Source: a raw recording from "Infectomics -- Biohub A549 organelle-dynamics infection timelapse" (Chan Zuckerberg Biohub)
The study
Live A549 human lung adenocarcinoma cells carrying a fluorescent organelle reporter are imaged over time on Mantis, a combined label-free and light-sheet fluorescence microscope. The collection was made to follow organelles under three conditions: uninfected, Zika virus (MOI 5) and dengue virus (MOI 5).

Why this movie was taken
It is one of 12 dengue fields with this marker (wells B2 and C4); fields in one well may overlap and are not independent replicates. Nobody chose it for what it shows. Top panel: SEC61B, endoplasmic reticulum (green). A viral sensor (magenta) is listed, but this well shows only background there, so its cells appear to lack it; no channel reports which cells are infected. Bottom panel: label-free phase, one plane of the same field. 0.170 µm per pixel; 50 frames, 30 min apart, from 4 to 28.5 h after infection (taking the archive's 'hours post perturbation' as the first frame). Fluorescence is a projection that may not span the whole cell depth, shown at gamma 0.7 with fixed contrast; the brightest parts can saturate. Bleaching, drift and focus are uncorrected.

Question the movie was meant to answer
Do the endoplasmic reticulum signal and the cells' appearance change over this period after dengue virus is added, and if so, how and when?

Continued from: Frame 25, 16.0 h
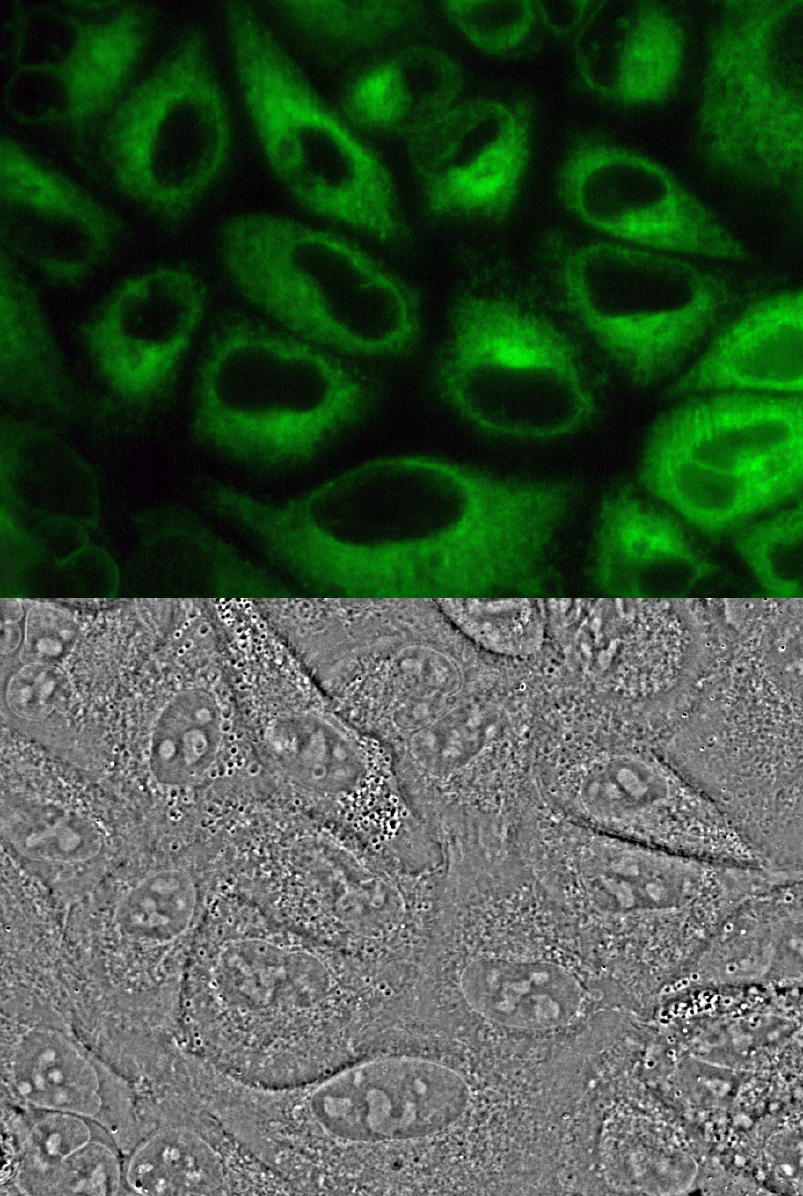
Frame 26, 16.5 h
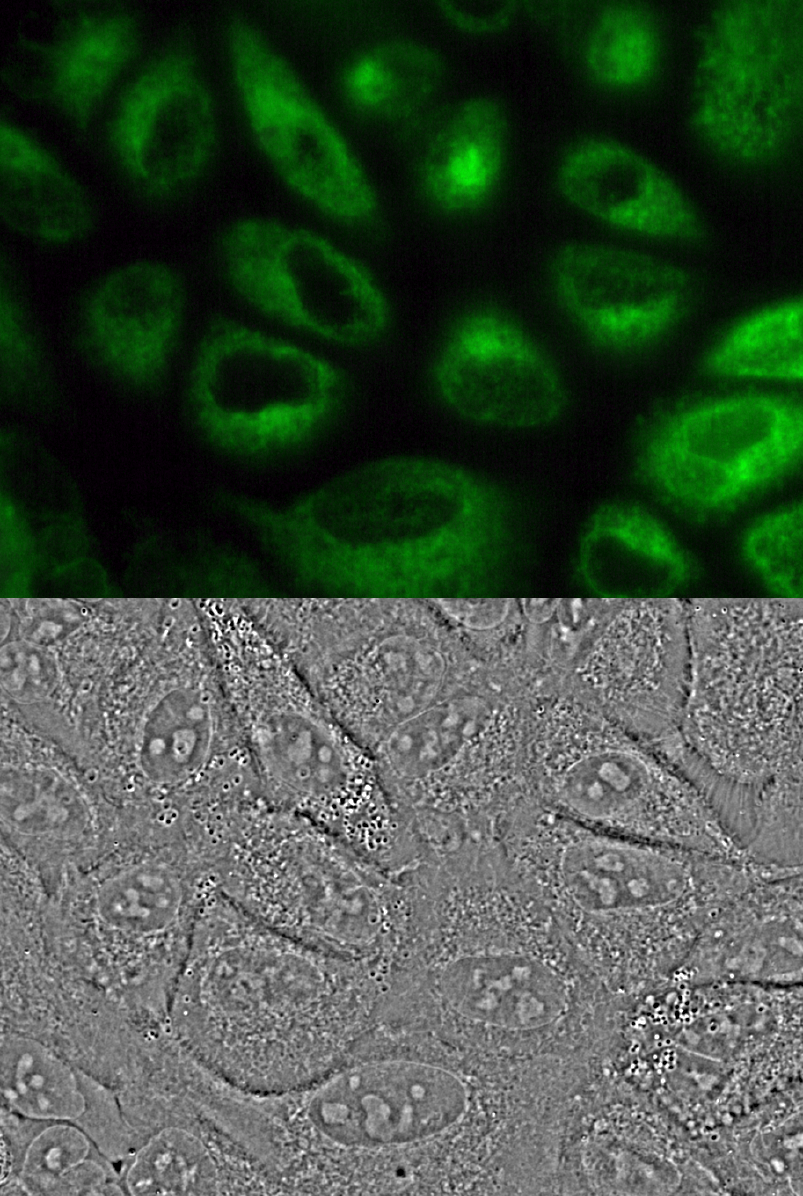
The cells have probably not withdrawn their ER. Across the field SEC61B again loses its peripheral lace and veils most nuclei, while phase shows the same cells still spread with clear nuclear outlines and nucleoli; as at 7.0 h, a higher fluorescence plane fits better than a viral collapse. The exceptions reveal cell height: the central lobed nucleus and the one below it stay largely dark inside, yet look blurred in phase under granular cytoplasm. These nuclei probably sit higher, in thicker cells, with cytoplasm beneath them.

A real movement is at the upper right, where the large cell pulls its edge back. Phase shows a newly steep margin with fine parallel strands beside it, probably retraction fibres anchored to old adhesions. It could be migrating or beginning to round; its nucleus is not clear enough to decide.

The lower bright cell's granules fan out from a compact row at its edge. The juxtanuclear ER mass right of centre keeps its position, so no new dengue-specific remodelling is evident.

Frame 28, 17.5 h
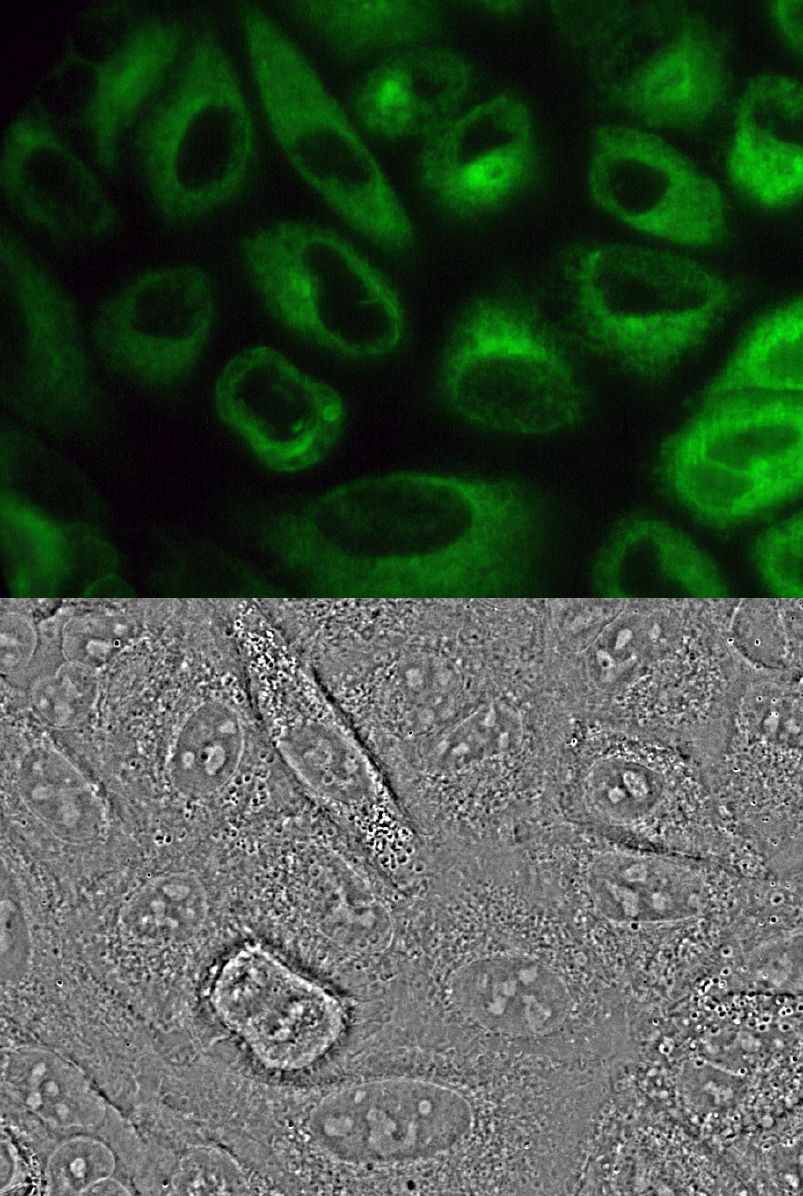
A fifth well-followed cell, below the central lobed one, is in mitosis and already separating its chromosomes. Its edges draw in by 17.0 h while ER pushes into the ragged nuclear space. By 17.5 h it is a compact, elongated, refractile block without visible blebs, and phase shows two dense clumps set apart along its long axis, which fits anaphase or early telophase. SEC61B forms an outer band around one dark space holding both clumps, with thin strands crossing it, as expected before ER wraps each chromosome set. Its fading nucleoli at 16.5 h were therefore probably an early sign of mitosis, not only of nuclear height.

The retracting upper-right cell gains a steep, refractile margin at 17.0 h, then a flatter cell with a dark nucleus occupies the edge; it may have divided, but the field cuts it off.

Nuclei reopen across the layer, and uninfected wells dim and recover at the same times, so focus rather than ER withdrawal explains it. Compact juxtanuclear ER persists right of centre and in the bright cell above it, where a small dark hole now shows. This fits dengue remodelling but, without an infection marker, does not prove it.

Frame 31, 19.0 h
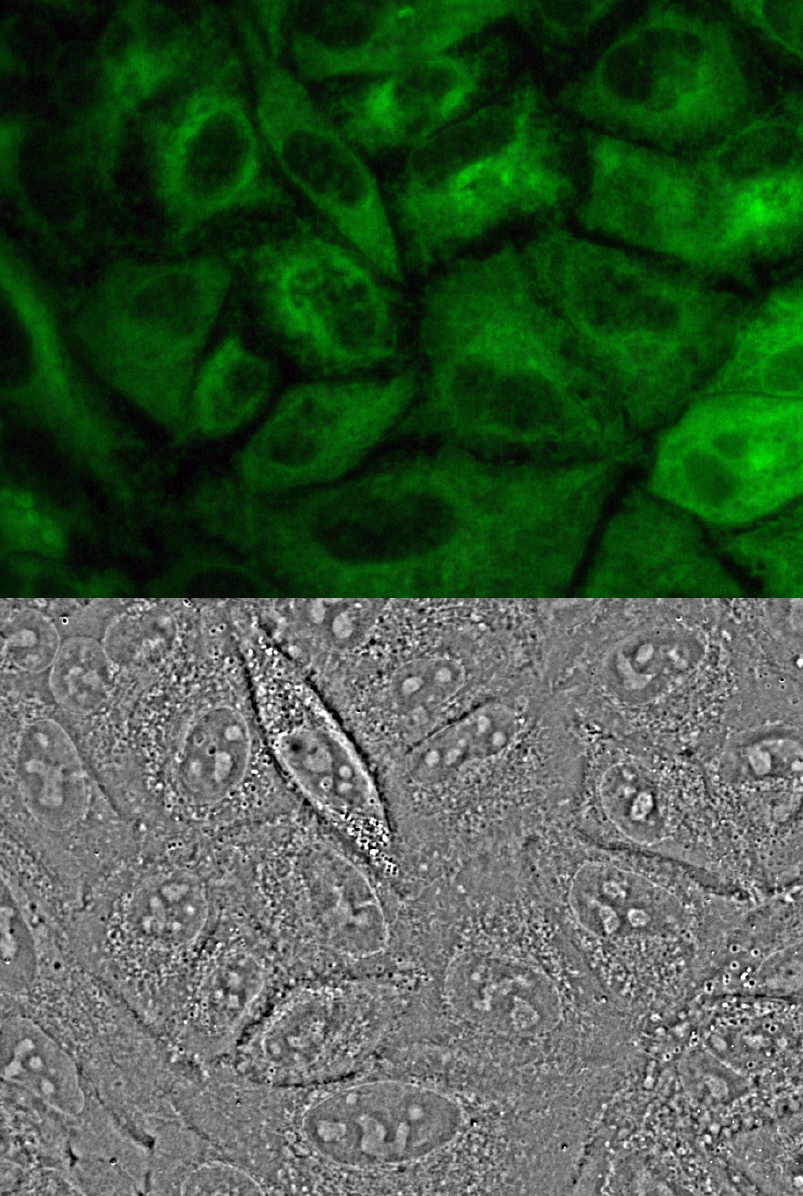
The fifth cell completes division, confirming mitosis. By 18.0 h two daughters have replaced the rounded cell, each already with an ER-rimmed nucleus; by 19.0 h both are flat with nucleoli visible. They spread unequally: the left one stays small, wedged between neighbours, while its sister lengthens to the right, perhaps because it has more free substrate.

Most of the change in ER appearance is probably optical. Nuclei are open and rimmed at 18.5 h, then veiled at 19.0 h as SEC61B forms broad, even sheets reaching the cell borders, while phase shows the cells unchanged. This fits a plane descending to the ER beneath the nuclei. The juxtanuclear cap right of centre fades into this basal sheet, so it probably lies higher up, beside the nucleus.

Dense, convoluted ER nevertheless persists in the bright cell above it and in the right-edge cell, and a similar mass now lies beside the central lobed nucleus. These masses probably extend deeper. Uninfected fields, seen at the same planes and times, show little of it, so they are good candidates for viral ER remodelling, though no marker shows which cells are infected.

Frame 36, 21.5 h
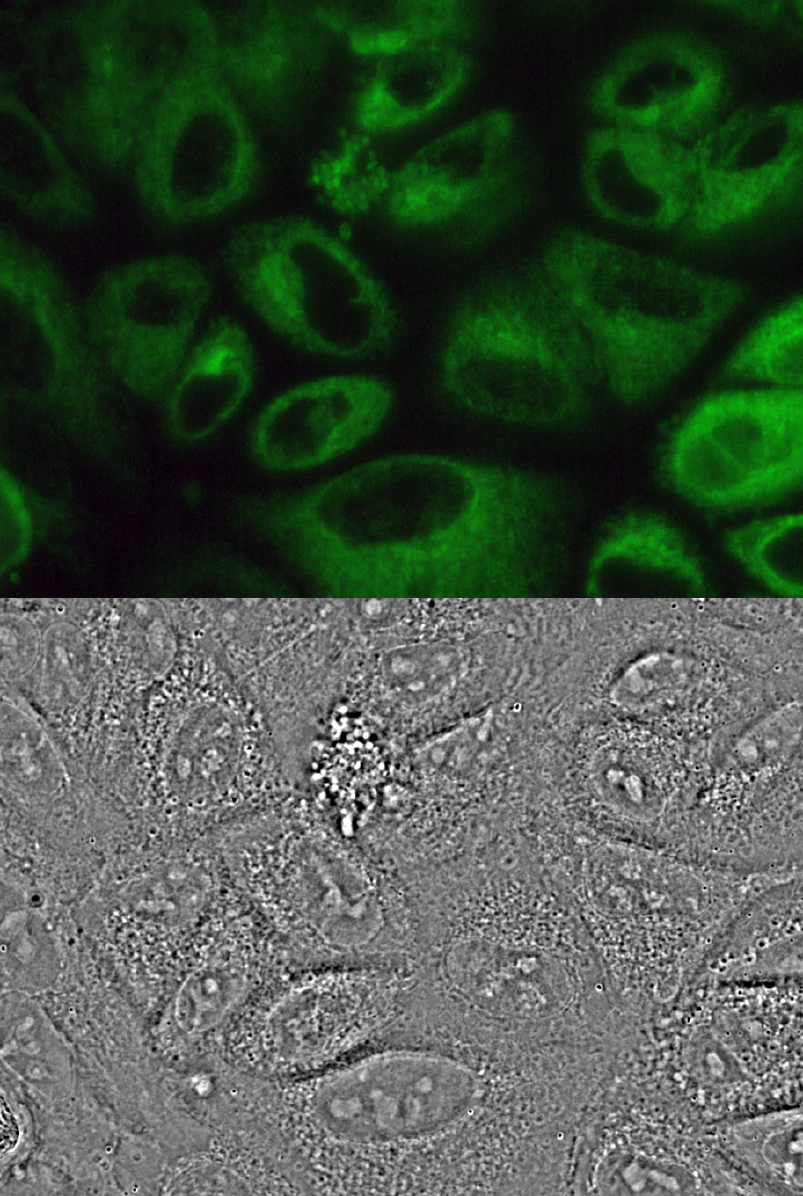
The first deaths appear, most likely by apoptosis. At the lower-left corner, where a rimmed nucleus lay at 18.0 h, refractile, blebbing material appears at 19.5 h, with small rounded SEC61B-positive bodies from 20.0 h; the border hides most of it, so this is probably a dying cell. The elongated, granule-rich cell follows. At 19.5 h it is still stretched, with visible nucleoli; by 20.0 h it has collapsed into a blebbing ball, unlike the smooth spheres of the dividing cells. By 21.5 h it is a heap of refractile bodies, with weak SEC61B in small rounded pieces. Caspase-driven actomyosin contraction and ER fragmentation into apoptotic bodies would explain this; slow fragmentation after rapid detachment argues against immediate lysis. Dengue can kill A549 cells by apoptosis (PMC3817122), though this cell was narrow and granular from early on.

The other neighbours stay spread, with nucleoli intact. Their nuclei open together by 20.0 h, then peripheral ER fades and flatter nuclei become veiled by 21.5 h, consistent with a rising focal plane rather than shared ER loss. Compact ER now sits beside the nucleus of the small daughter of the last division. In the lower bright cell, a SEC61B-positive partition persists between dark nuclear lobes, probably apposed envelopes or a deep fold.

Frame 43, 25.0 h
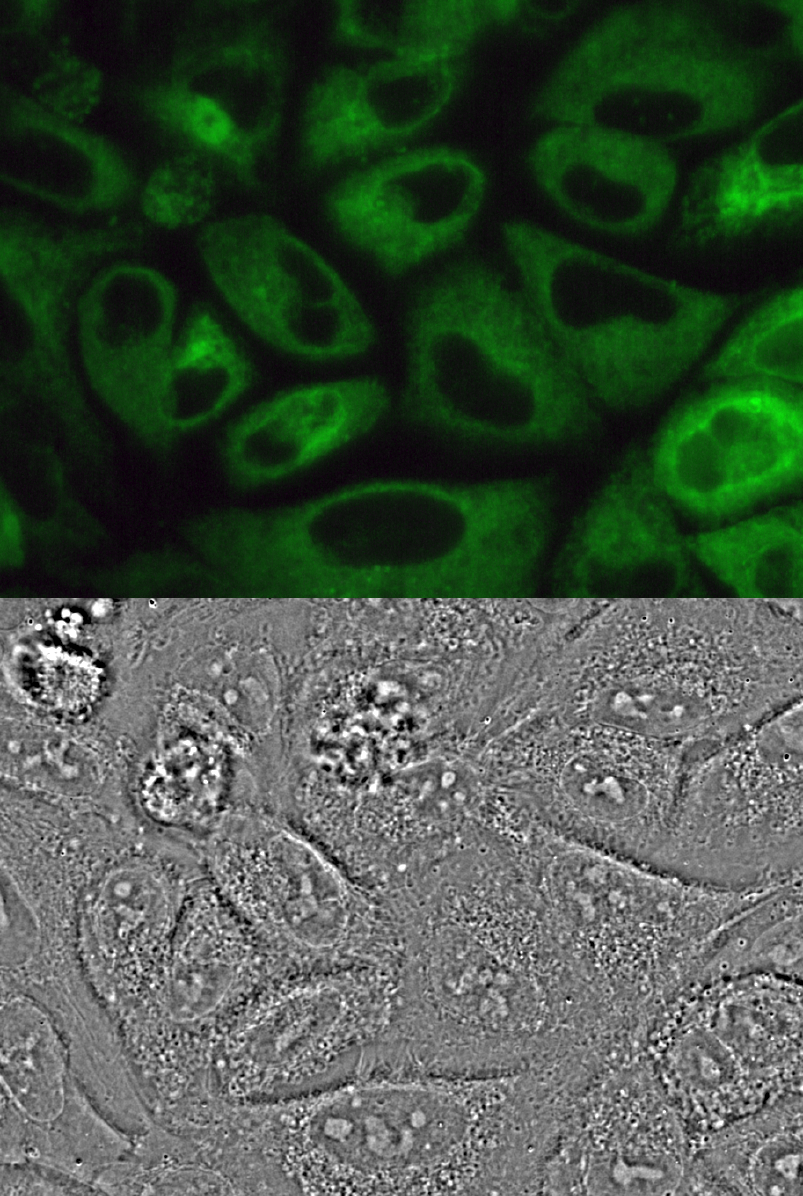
Another cell dies, near the upper left, following the same apoptosis-like course as the granular cell. It is spread with clear nucleoli at 21.5 h, but by 22.0 h it has collapsed into a blebbing ball with SEC61B-positive blebs, and by 23.0 h its ER lies in scattered small bodies. A further refractile heap appears in the upper-left corner by 23.5 h, either another death or displaced remains. Because the upper-left cell looked ordinary beforehand, pre-existing granularity does not explain every death. Uninfected fields imaged alongside show no such heaps building up, so light or culture stress alone is unlikely, and late dengue toxicity is the more plausible cause.

A surviving neighbour moves into the vacated space with a compact juxtanuclear ER mass, which encloses a small dark hole by 25.0 h. The small daughter of the last division keeps its bright ER cap, and the upper-right edge cell develops coarse, bright ER from 24.0 h while nearby cells keep even sheets. These are candidates for remodelling, though centrosomal organisation or cell thickness could contribute.

The layer-wide ER fading at 22.5 h largely reverses by 24.5 h and is shared with uninfected wells, again consistent with focus, and the lower bright cell's nuclear partitions persist.

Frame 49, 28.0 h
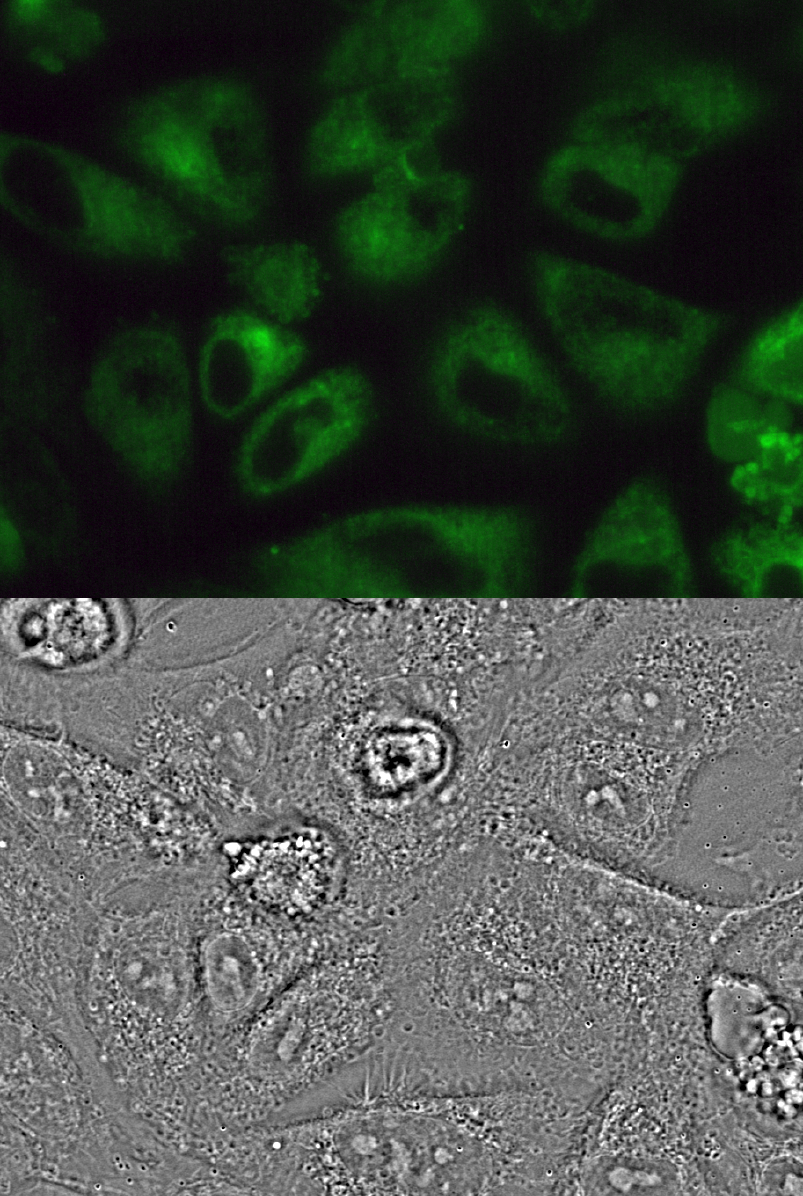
Cell death continues: two more cells collapse in an apoptosis-like way. The oval cell with a partitioned nucleus, left of centre, develops a steep edge at 25.5 h and by 26.0 h is a blebbing mass beside one large, SEC61B-rimmed bleb, which is gone by 27.5 h. The lower bright cell gains a round SEC61B-rich spot beside its nuclear lobes, obvious from 26.0 h, then breaks into ER-filled blebs by 27.5 h. The spot could be stacked ER, aggregated protein or an engulfed fragment. Late dengue toxicity is plausible, since uninfected cells under the same imaging do not die this way, but high reporter expression may add to it in the bright cell.

The older heaps become compact balls, while ER and nuclei persist in the cells beneath, favouring remains lying on living cells. The left-edge cell extends into vacated space, where small refractile debris now overlaps it, perhaps being engulfed.

The candidates for remodelling diverge: the upper-left ER hole disappears and the coarse-ER edge cell loses that texture and withdraws, but the small daughter of the last division keeps a bright, compact ER cap. The layer's dimming eases at 27.0 h and returns by 28.0 h, so part of it is still focus.

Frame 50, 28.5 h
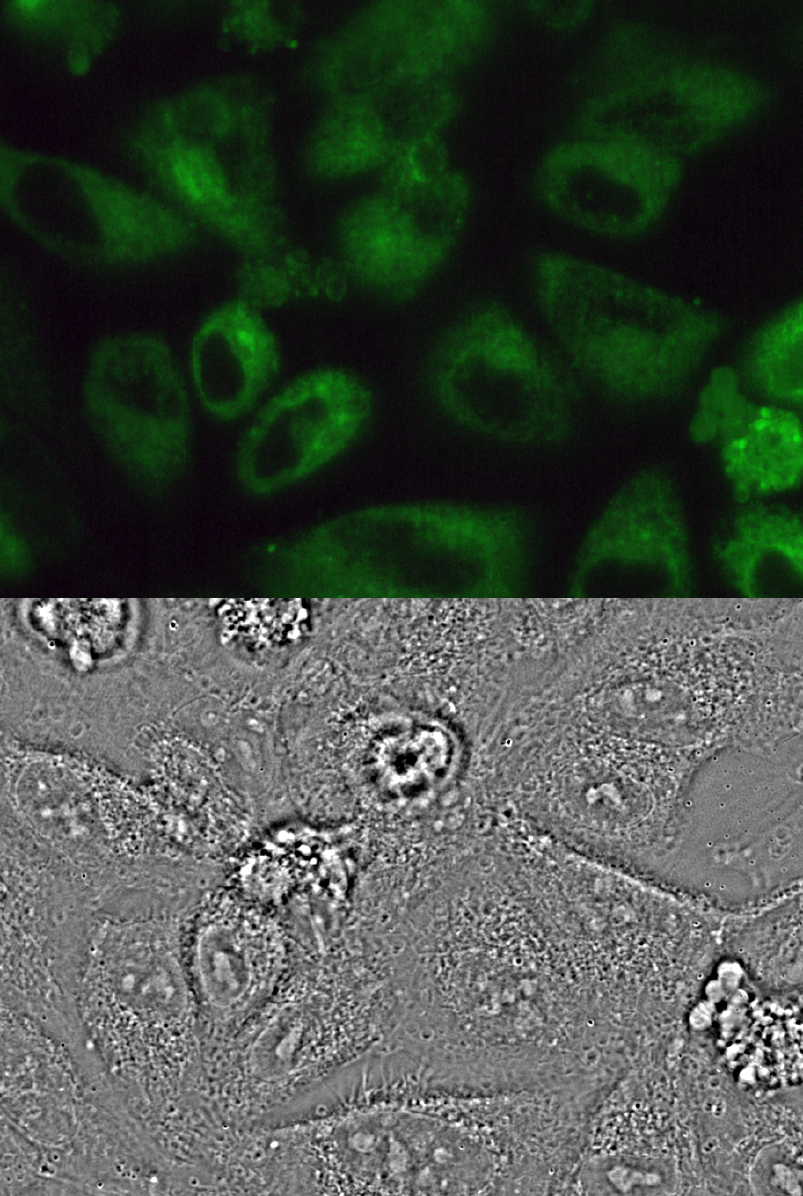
Apoptosis-like breakdown continues in cells already dying. Left of centre, the rounded remains of the oval cell loosen into an irregular refractile cluster, and their SEC61B separates into small ring-outlined bodies, consistent with ER-bearing apoptotic fragments. In the lower bright cell, one large smooth bleb gives way to several smaller ones while granular ER packs into a ball, so the corpse is still being reshaped. A new refractile heap with punctate SEC61B appears at the upper edge; it may be another death or remains that drifted in.

The small oval cell below the fragmenting remains draws in its right side and gains a steeper edge, but keeps a rimmed nucleus and nucleolus, so neither mitosis nor death can be called. Most other survivors keep spread ER and intact nuclei.

The movie ends with two late trends: scattered death from about 19.5 h, and compact juxtanuclear ER in a changing set of cells from about 14.5 h. Both recur in another dengue well and are absent or weak in uninfected fields, which makes dengue the likeliest common cause. Without an infection marker, neither can be assigned to infection in a particular cell here.

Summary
SEC61B marks the ER, the membrane that feeds new proteins into the secretory pathway, encloses the nucleus and, in other work, houses dengue replication. From 4 h the A549 cells formed a spread layer with continuous ER, visible nuclear rims and nucleoli. Between 5 and 18 h several cells divided. They rounded, ER moved outward from the chromosomes, and each daughter inherited ER, rebuilt a rimmed nucleus and usually respread within about two hours. Lace and nuclear veiling repeatedly changed across the layer and reversed; the deep dips at 7.0, 17.0 and 22.5 h also occur in uninfected wells, so they reflect focus or acquisition, not ER loss.

From about 14.5 h more cells carried bright, compact ER beside the nucleus. Individual masses shifted or faded, but such patches stayed at about 2% of the ER area, from 0.3 to 0.4% before 12 h. From 19.5 h cells died in an apoptosis-like way: probably one at the lower-left corner (19.5 h), then the granular cell (20.0 h), one at the upper left (22.0 h), the oval cell (26.0 h) and the lower bright cell (27.5 h), their ER breaking into blebs and small bodies. At 28.5 h most survivors kept spread ER and nuclei, but the signal was dimmer.

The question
Yes, with limits. Appearance changes: division is evident until about 18 h, and scattered death from 19.5 h leaves refractile, blebbing remains over about 5% of the field at 28.5 h. The ER does not collapse across the layer, but compact juxtanuclear patches rise from about 14.5 h. Both changes appear in a second field of this well and in another dengue well (compact ER rising there by about 20 h, death from about 22 h), while three uninfected fields keep compact patches near 0.2 to 0.5% and remains at about 1% or less. Light exposure alone is therefore an unlikely cause and dengue a plausible one. It is not proven for any cell: no channel here reports infection, the uninfected fields come from one well, and replication vesicles lie below this resolution. The final SEC61B signal is 38% of its 6.5 h value, against 79 to 93% in uninfected fields; but it is 77% in the other dengue well, so focus, bleaching, expression and cell loss cannot be separated from a viral effect.

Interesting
1. Compact ER precedes death by about 5 h and is seen in dengue fields but hardly in uninfected ones. Flaviviruses, including dengue, concentrate ER into perinuclear replication compartments, for Zika rising from 16 h (PMC10754076), and this may be the same process. Moderate confidence for the difference, low for its identity. Staining viral double-stranded RNA and NS3 in the same cells, with more uninfected wells, would test it.

2. I followed no complete division after 18 h, whereas cells in the uninfected fields were still dividing at 25 to 28 h. Infection may halt the cell cycle before killing cells, or dividing cells may have been few by chance. Moderate confidence, because one field holds few cells. Cell-cycle and caspase reporters with viral staining, compared across many wells, would separate these.

3. Two cells that died late had partitioned or multilobed nuclei, and one was among the brightest for SEC61B, gaining an ER-rich spot before breakdown. Prior genome damage or reporter load may sensitise cells to infection; a binucleate cell in an uninfected field survived to the end. Low confidence from so few cells; track many cells, scoring nuclear shape, expression, infection and fate, with ER-stress reporters.

